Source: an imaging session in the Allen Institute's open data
# Eight pulses of glutamate on one dendrite in mouse visual cortex

For eleven minutes a microscope watched one cell body and two scraps of dendrite near the top of a mouse's primary visual cortex. Most of what it saw cannot be told from noise. But eight times, a spot on the flank of one dendrite roughly tripled its glutamate signal, held it for about a tenth of a second, and fell back. A spot five micrometres away did not detectably follow. The pulses lasted more than twice as long as a single release of transmitter should appear to last. The likeliest reading is that an axon passing this dendrite occasionally fired a short burst.

A second spot, beside the cell body, carried a faint signal without such pulses. Ten other candidate spots showed nothing convincing, and the neuron's own voltage could not be read. This is therefore a small case study of synaptic input, and it says nothing about visual tuning.

## The system and the experiment

A cortical neuron receives thousands of excitatory synapses, mostly on its dendrites. When a spike reaches one of them, the presynaptic terminal may release a vesicle of glutamate, which acts on receptors across the cleft and is quickly cleared. The neuron combines these brief, local inputs into a membrane voltage and sometimes a spike of its own. To learn the rule it follows, one would like to watch input and output together.

This session tested two fluorescent sensors meant for that purpose. The green one, iGluSnFR4f, sits on the cell surface and brightens when it binds glutamate. On axon terminals in living mouse cortex, its response to one spike rises in under 2 ms and decays with a time constant of about 26 ms (Aggarwal et al., Nature Methods, 2025). The red one, VADER, reports voltage. Its published version brightens during a spike by about 40% in cultured cells and about 70% in living cortex, and responds only weakly to smaller depolarisations (Yang et al., bioRxiv, 2026).

The mouse was a five-month-old wild-type male, head-fixed on a running disc and presumably awake. No visual stimulus is listed, and neither running nor pupil size was recorded. A SLAP2 two-photon microscope scanned small selected patches while tracking the motion of the brain. The main plane, at a listed depth of 83 µm, gave 653 seconds of signal, of which 1.6% was discarded. Over that time its green light faded by 21% and its red light by 34%.

A second plane, 45 µm deeper, failed early and left only 56 usable seconds, too little to judge its two candidate sites. It did provide a check on timing and motion. The two planes reported the same sideways movements to within 30 ms, and their depth movements agreed with a correlation of 0.80. The deeper plane's were about twice as large, however, so depth shifts in micrometres are approximate.

## The two sensors are distributed differently in the cell body

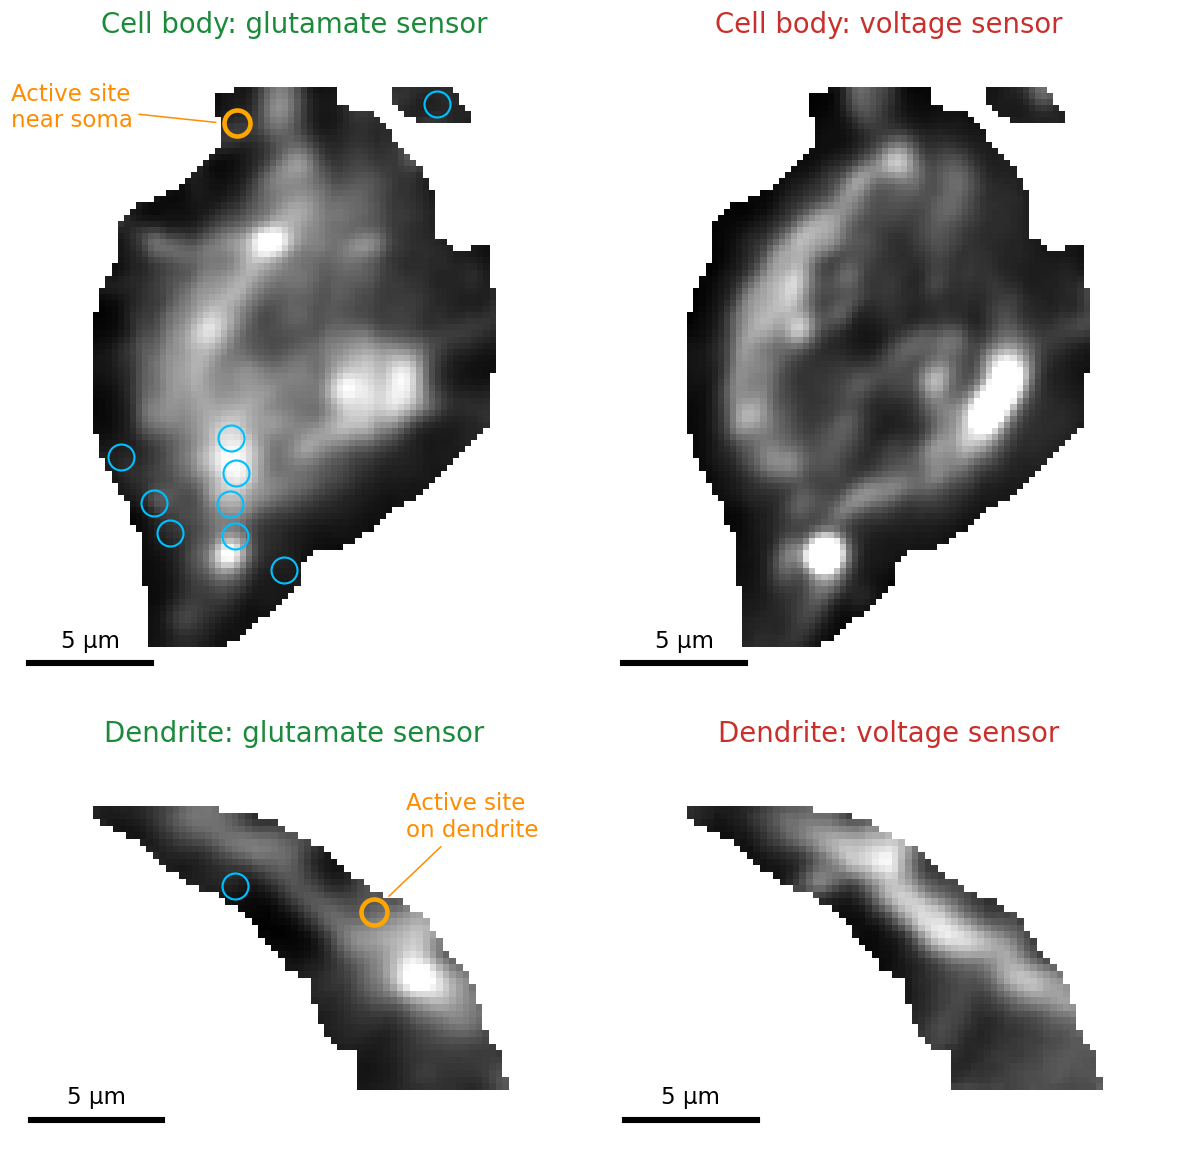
The pictures show average brightness, with circles on the twelve candidate glutamate sites. Each site is a sampled area about a micrometre wide. Orange marks the two that proved active.

The cell body measures about 11 by 13 µm, and its type is unknown. The voltage sensor outlines it as a broken ring with a few bright clumps. The glutamate sensor overlaps this ring but is spread more through the interior, with its brightest bands up to about 2 µm inside the red rim. The cell body patch supplies over 80% of the imaged light in each colour.

Much of the green sensor in the cell body may still be on internal membranes, where it cannot meet synaptic glutamate. The four candidate sites on the brightest part of the cell body showed no convincing activity, though neither did six dim ones. Both active sites were about a third as bright as those four, and lay beside a labelled process, where a spine might sit. No spine is clearly resolved at either.

The dendrite in the lower pictures carries both sensors and lies about 120 µm from the cell body. The tissue between them was not imaged, so it may belong to another neuron.

## One dendritic site receives rare, large, local pulses

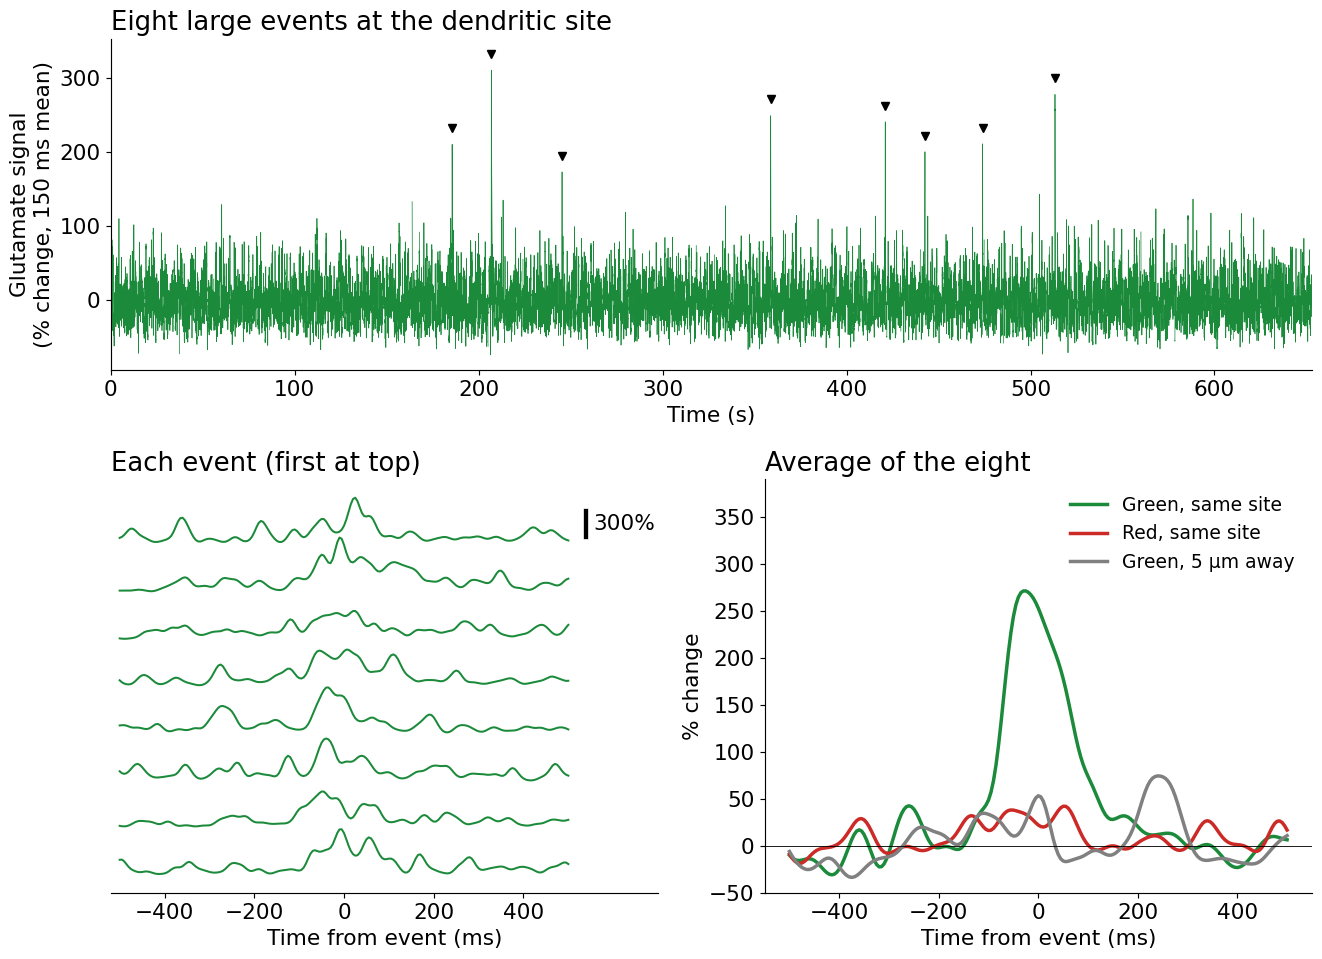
The dendritic site produced eight large events, about 0.7 per minute, separated by 21 to 113 seconds. Averaged over 150 ms, they raised its fluorescence by 173 to 311% above its resting level, with a median of 226%. That is six to eleven times the standard deviation of its signal.

Dim spots throw up false peaks, because photons arrive at random. But when this site's signal was cut into 50 ms pieces and shuffled, it yielded on average 0.7 events of that size, and never more than five in 2,000 shuffles. No other site in the plane, in either colour, produced more than three.

The pulses stayed local. During them, the site 5 µm away on the opposite flank of the dendrite changed by 17 ± 14% (mean and standard error), within chance. Its later bump in the figure comes mostly from one event and is also within chance. The active site near the cell body changed by −5%. The green light of the whole field rose by only 2%, where a pulse covering this whole stretch of dendrite would have raised it by about a quarter.

Motion is the obvious rival, because a bright knob lies less than 3 µm from the site. The image was indeed slightly displaced during the events, by about 0.13 µm along one axis. However, at other moments when the tissue sat in nearly the same position and depth, the site's brightness changed by −2% on average. Even sliding the knob fully onto the site would only have doubled its light.

The probable source is a single presynaptic terminal, or a few close together, since dilution and uptake by transporters are known to confine released glutamate. The true width of the pulses is unknown: the site lies at the edge of the scanned patch, and its only neighbour is a dim spot that never showed activity of its own. The rate of 0.7 per minute counts only the largest events. With all eight removed, the site still held a faint signal above noise, so smaller releases probably went uncounted.

## The pulses last longer than a single release should

The shortest interval containing three quarters of an event's extra light ranged from 80 to 170 ms, with a median of about 115 ms. For comparison, simulated single releases with the sensor's published decay and the same total light were placed in this site's own noise and detected in the same way. They gave a median of 45 ms. Fewer than one in a thousand sets of eight simulated releases were as long as the real set. Smaller releases, detected only with the help of noise, gave medians of at most 65 ms.

Glutamate therefore seems to have been supplied repeatedly over about a tenth of a second. A burst of presynaptic spikes would do this. Cortical pyramidal neurons are known to fire high-frequency bursts against a sparse background (for example, in awake rat prefrontal cortex; Boudewijns et al., Frontiers in Cellular Neuroscience, 2013). At some synapses the early spikes of a burst also make release by later spikes more likely.

The burst remains an inference. Several events have more than one hump, but noise makes humps of similar size, so spikes cannot be counted. A single release would last as long if slow clearance at this spot, or a slower sensor, made the decay about three times the published value. And since only large events could be seen, bursts may be a small minority of what this synapse transmits.

## A site beside the cell body has a weaker signal of its own

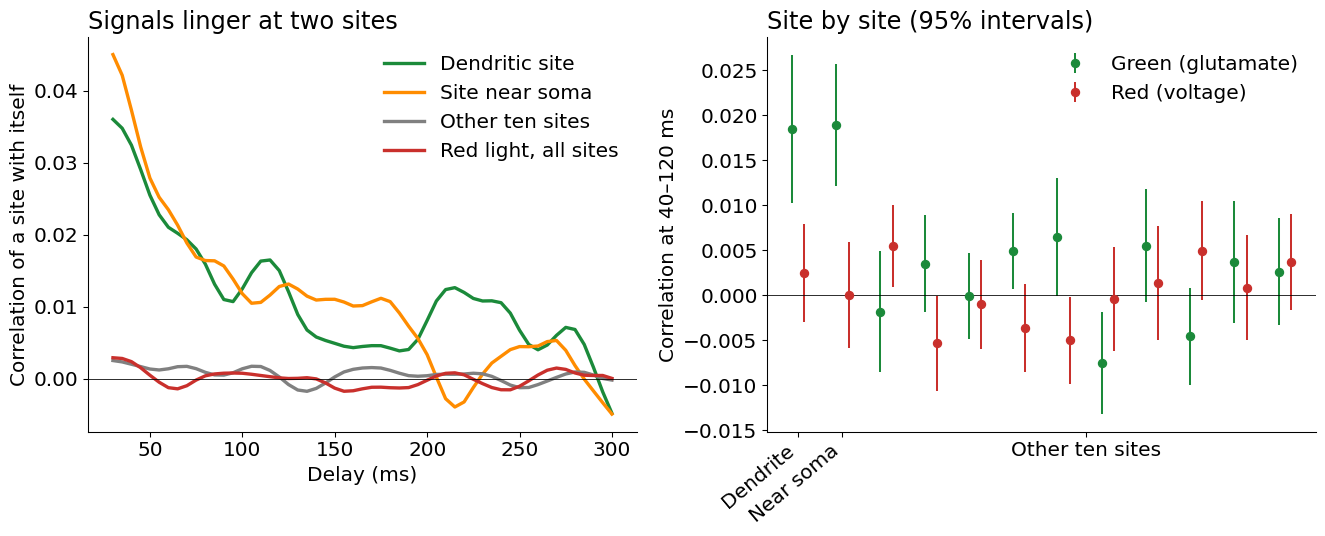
A synapse can reveal itself even when no single event stands out. Photon noise in this recording is forgotten within about 30 ms, whereas glutamate arriving in clusters makes a bright moment predict another slightly later. The figure shows this persistence, measured as the correlation of each site with itself 40 to 120 ms later, above its level at longer delays.

Two of the twelve sites showed it. One was the dendritic site. The other lay about 9 µm from the centre of the cell body, next to the root of a process leaving it. Both had a correlation of 0.019, which is small but about five times its standard error. The other ten sites averaged 0.001, and the red light at all twelve averaged zero.

At both active sites the persistence appeared in each half of the recording and survived accounting for tracked motion. It was nonetheless clearest while the tissue moved, at 0.031 on the dendrite and 0.023 near the cell body. In stillness it was 0.010 and 0.013, only about twice its standard error.

The site near the cell body behaved differently from the dendritic one. It produced only one event by the strict standard that gave eight on the dendrite. Its signal faded over about 70 ms, with a plausible range of 40 to 140 ms. Many small releases arriving in clusters, each lost in the noise, would look like this. The evidence is weaker here, since the site borders both a bright process and the edge of the scanned patch, and untracked motion cannot be fully excluded.

The two active sites, 113 µm apart, did not detectably fluctuate together. Their correlation was 0.009, where chance spans about ±0.03. Different axons probably drive them, though noise this strong would hide moderate shared input.

The ten remaining sites should not be called silent synapses. Many may not be synapses at all, and ordinary single releases would have been missed at any of them.

## The neuron's reply cannot be read

During the eight glutamate pulses, red light at the same spot rose by about 35%, which is well beyond chance (p < 0.001). It is tempting to see the dendrite depolarising in response to its input.

A duller explanation is enough. The added red light amounted to 11% of the added green light. In the other dendritic patch, which was bright in green and nearly dark in red, red brightness followed green at a ratio of 9%. If that ratio reflects green sensor light leaking into the red detector, leakage alone predicts a rise of about 29%, indistinguishable from the one observed. A true depolarisation is possible, but these events do not demonstrate one.

Nor did the cell body show identifiable spikes. The red light of the whole field had 19 to 25 large upward peaks, depending on how its resting level is drawn. Noise of the same shape gives about 15, with a range of 8 to 24, so any excess is marginal. This does not mean that the neuron was quiet. The available signal is blurred over about 20 ms, which would shrink a spike to roughly 5% or less, against noise of 11%. The microscope also took much faster measurements aimed at cell bodies, but they were not among the data available here.

## Movement dims the cell without evidence of reduced input

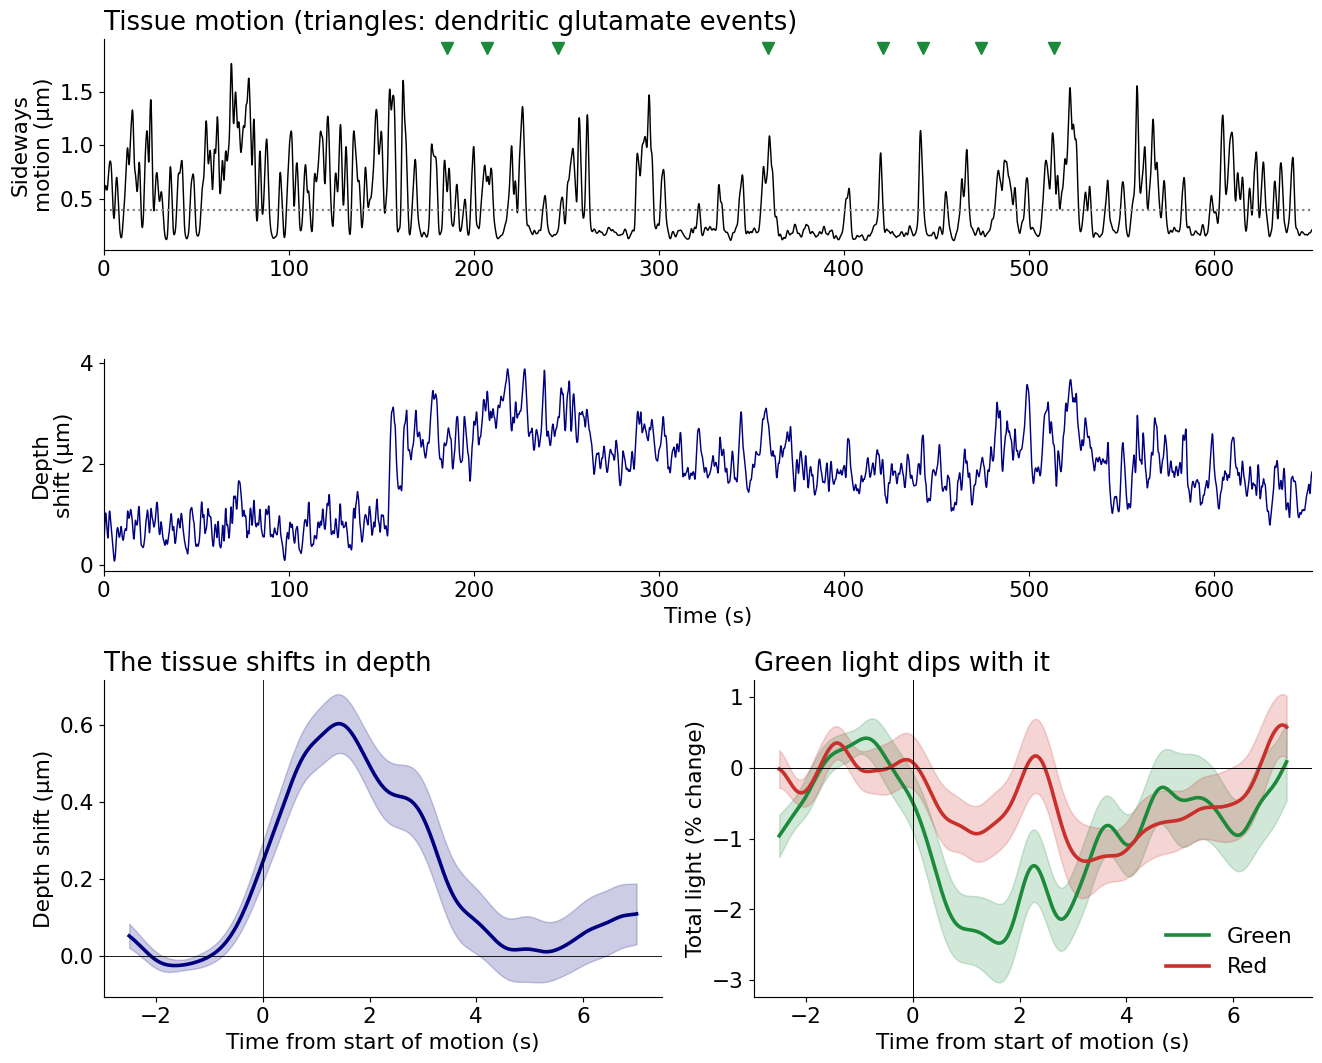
The brain's own motion is the only trace of behaviour. The tissue was in motion for 48% of the recording, meaning sideways jitter above 0.4 µm, in 61 bouts with a median length of about 3 seconds. These bouts probably mark running or changes of posture.

In 34 bouts that began from rest, the tissue shifted in depth by 0.5 µm over the next one to three seconds. Total green light fell by 2.1 ± 0.4%, while red light changed by only −0.5 ± 0.4%. Taken at face value, movement suppressed glutamate input to the cell.

Yet green light also followed depth when the tissue was otherwise still, falling by 4.4% per micrometre. That relation accounts for the entire dip, leaving 0.1 ± 0.4%. The dimming is thus probably optical, although depth was judged from the same images as brightness. Small structures are known to change brightness as locomotion shifts the focus (Ryan et al., Journal of Physiology, 2020). Changes in blood vessels can also alter the fluorescence of cells that carry no activity sensor (Yogesh et al., eLife, 2025), and the two causes cannot be separated here.

Whether movement affects the active sites is unresolved. Each was less than 2% brighter during motion, within chance. Six of the eight dendritic pulses came during motion, which is suggestive but not reliable (p = 0.12 over the whole recording).

One coincidence complicates that count. At 154 seconds the tissue stepped about 1.7 µm in depth and never fully returned, and both colours dimmed by about 8%. All eight pulses came after the step. Within that later period, singled out after the fact, their link to motion is slightly stronger (p = 0.04). The step may have brought the synapse into better focus, but the site grew no brighter and its faint signal was already present beforehand. The axon may instead have become more active, or the timing may be chance: eight randomly timed events would all fall that late about one time in nine.

## What this session adds

In this one mouse, one dendritic site received rare, local glutamate pulses lasting about a tenth of a second, and one site beside a cell body carried a fainter signal with no detectable relation to it. The local nature of glutamate transmission and the burstiness of cortical firing are known from other work, and together they offer a simple account of the pulses. Which axon made them, what it was responding to, and whether the receiving neuron fired in reply all remain unknown.

